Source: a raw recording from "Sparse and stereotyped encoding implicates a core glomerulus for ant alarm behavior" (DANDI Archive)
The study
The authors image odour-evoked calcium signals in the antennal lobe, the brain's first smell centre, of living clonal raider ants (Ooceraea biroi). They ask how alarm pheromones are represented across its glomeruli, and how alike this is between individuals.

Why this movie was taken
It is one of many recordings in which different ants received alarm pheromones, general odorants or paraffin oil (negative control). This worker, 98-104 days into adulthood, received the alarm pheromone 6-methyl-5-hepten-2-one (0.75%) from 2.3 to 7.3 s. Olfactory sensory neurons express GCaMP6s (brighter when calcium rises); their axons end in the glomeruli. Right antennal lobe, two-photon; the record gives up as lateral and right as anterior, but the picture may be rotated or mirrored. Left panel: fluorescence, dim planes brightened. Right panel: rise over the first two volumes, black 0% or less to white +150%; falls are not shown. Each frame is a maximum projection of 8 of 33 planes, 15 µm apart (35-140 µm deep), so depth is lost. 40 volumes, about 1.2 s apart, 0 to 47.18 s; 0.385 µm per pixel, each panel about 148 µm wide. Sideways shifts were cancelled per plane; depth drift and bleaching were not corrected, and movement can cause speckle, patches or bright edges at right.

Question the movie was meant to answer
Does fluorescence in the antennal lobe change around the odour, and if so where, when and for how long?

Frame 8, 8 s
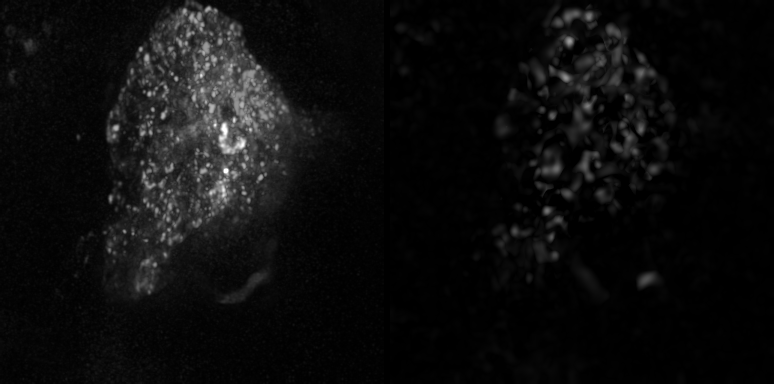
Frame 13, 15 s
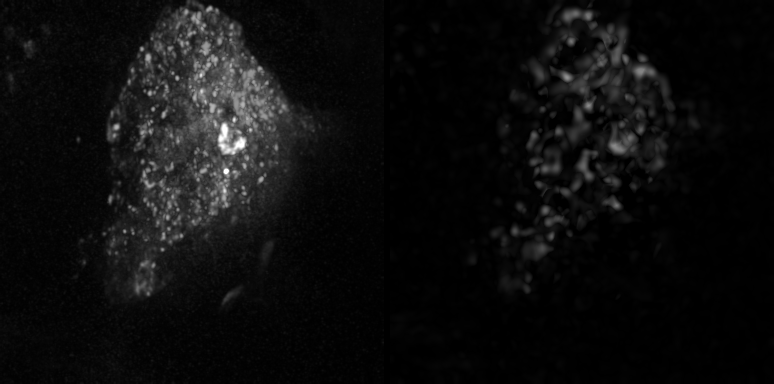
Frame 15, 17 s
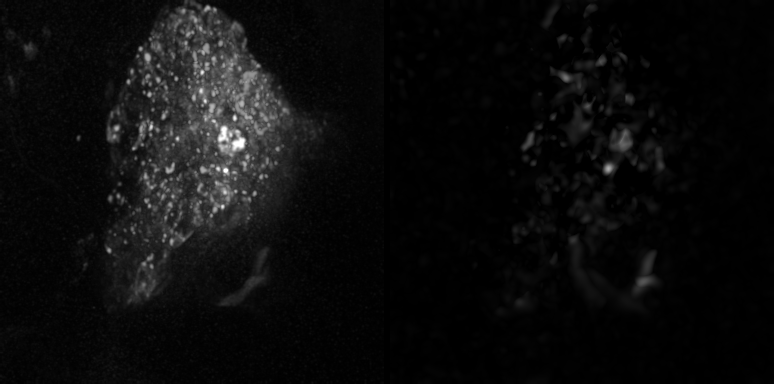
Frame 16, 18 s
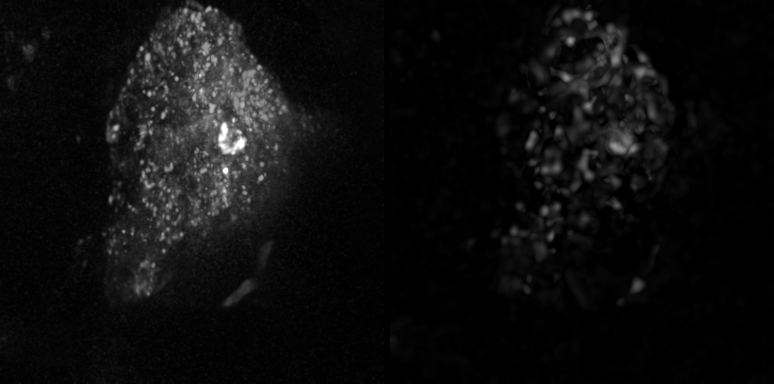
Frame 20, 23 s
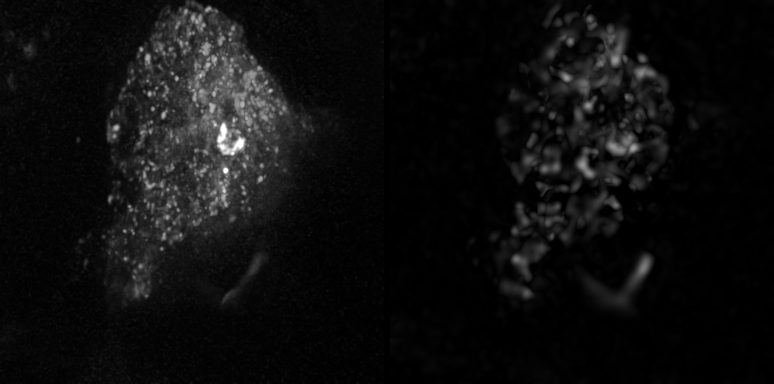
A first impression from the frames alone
One glomerulus loads with calcium slowly after a 5 s alarm pheromone pulse and stays loaded for about 40 s. Seen: the cluster climbs from about 8 s, levels off near 20 s and is still raised at 47 s. It keeps a rounded focal rise at 17 and 27 s, when most other rises vanish because the lobe is nearly back at its baseline position. Known: GCaMP6s decays within a few seconds once calcium falls, so the indicator alone cannot hold a plateau this long. Inference: the axons keep firing, calcium clears slowly, odour lingers at the antenna, or a spontaneous state change began by chance near the odour. A sensory input that outlasts the stimulus several-fold could hold an alarm state after the vapour has gone. The summary reports a similar slow rise in another, steadier ant and none in one paraffin oil control, which raises interest without proving cause.

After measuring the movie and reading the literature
A smell centre spot stays bright after odour
In a living ant's first smell centre, one ring-shaped cluster of smell-nerve endings slowly brightened around a 5-second alarm odour and was still bright 40 seconds later, as did a similar cluster in one other ant, but whether the odour caused it is untested.

What is missing comes first. No paraffin trial of these ants, long baseline, raw depth stack or odour-clearance measurement was available, so the cause of this signal is untested.

The signal itself is real. A ring-shaped cluster of sensory terminals, probably one glomerulus, brightens slowly and stays bright to the end of the recording. The lobe moves in depth after the first frame, but frames 15 and 23 return near the starting pose. There the ring is 1.38 and 1.45 times its first value, and none of 400 control discs exceeds it; frames 24-40 exceed frames 3-7 by 1.31 against a control maximum of 1.07. Movement still matters: ring dF/F is only 23-26% in those matched frames against 40-50% nearby, and the first 10% step starts before the odour. Saturation clips the left panel. The maximum projection of 8 of 33 planes could by itself brighten something moving toward a sampled plane; pose matching argues against that here.

With the main movie, the ring rises beyond its neighbours in 2 of 4 ketone trials, 2 of 3 ants. In a second trial of the first ant it rises 1.35 times, inside the neighbour range, and a second focus rises more. A third ant shows no rise. Neither the 4-methyl-3-heptanol nor the paraffin trial shows one. Ants were matched by position and shape only. Two of four against none of two is 40% likely by chance.

The other clear ant is the steadiest. Another glomerulus there rises during the odour and is gone by about 17 s, while the ring climbs mainly from about 8 s and is still growing near 42 s. So the method detects an ordinary response, and the ring behaves differently. Its whole-disc trace creeps up 7% earlier, so a sharp delay is not shown. The quick neighbour argues against much lingering vapour unless the ring is more sensitive.

I put an odour contribution at about 50%, spontaneous slow activity at about 38%. For the latter, the ring starts brighter than the lobe in all six movies, and other foci rise at unrelated times. Continued firing, residual odour and slow calcium clearance cannot be told apart, and holding an alarm state is speculation.

The nearest opened papers are PMC5960692, with prolonged post-odour calcium in fly sensory axons, and PMC11265976, with one slower-declining response in this ant. What may be new is the slow sustained climb in one ant glomerulus; the source paper could not be read and may already plot it. The decisive test is interleaved paraffin and ketone trials in one ant with a minute of baseline.

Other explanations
1. Spontaneous slow activity of this glomerulus (about 38%). For: ring is brighter than the lobe at the start of all 6 movies (1.45-2.27 times); other foci rise at times unrelated to the pulse: (128,190) near 28 s and (161,169) at about 18-32 s in rec_15998007, (167,133) near 25 s in the main movie. Against: no large rise in the 2 non-ketone trials; their 10% falls are inside the neighbour range, so they do not prove independent drift.
2. Carry-over or recovery from earlier trials (about 8%). The companion paper gave each ant 21 odour trials in random order; order here unknown.
3. Depth drift (about 4% as the whole cause). It makes the first 10% step and roughly half of the dF/F plateau in the main movie, but the pose-matched ring still exceeds 400 of 400 discs.
4. Projection: 8 of 33 planes, 15 um apart, maximum-projected with dim planes brightened, so a structure moving toward a sampled plane can brighten and overlying glomeruli merge. Pose matching argues against this in the main movie; in rec_15998007 pose declines gradually and axial registration was not possible. The raw 33 planes were not available. No averaging or excerpting in time: all 40 volumes are shown; dF/F uses a two-volume baseline.
5. Display scaling: one fixed contrast per movie cannot create the rise; it clips it.
6. Indicator decay alone: GCaMP6s decays in seconds (established knowledge) and cannot explain a climb after the pulse.

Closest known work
PMC5960692 (opened), nearest for kind: fly receptor-neuron axons show on, off and prolonged calcium responses after odour offset. Same: sensory-axon calcium outlasting odour. Differs: fly, general odours for 10 s; the passages read show no 40 s plateau.
PMC11265976 (opened in part), nearest for system: same group, species, indicator and method; 3-hexanone responses in PGb decline more slowly in old ants. Differs: other odour, slower decline and not a slow climb.
PMC13733831 (abstract only): spontaneous calcium events in raider ant sensory neurons, in pupae; a precedent for the rival, not in adults.
PMC11449909 and PMC2841603 (search openings only): leads, not tests.
Left as new: a slow, sustained climb in one ring-shaped ant glomerulus in 2 of 4 ketone trials, if the unread source paper does not show it.

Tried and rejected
Late-minus-early maps: dominated by movement speckle in several movies. Automatic peak picking: many hits are edges, other structures or noise. 'Rises only when dim at start': not clean (start/lobe 2.01, 1.76, 1.45 rise; 1.67 flat; 2.04, 2.27 do not rise). Fast odour-locked glomerulus in the main movie: not above movement; in rec_15993816 a possible one, dF/F 44% at frame 6, but that movie shifts in depth. Onset fits as proof of odour locking: rejected, because 5.25, 3.25 and 11 s differ and are affected by pose. Absolute brightness between movies: not used, contrast is set per movie. In rec_15993816 a second focus (138,130) rises more than the ring (up to 2.4 times), so 'only one glomerulus' does not hold there.

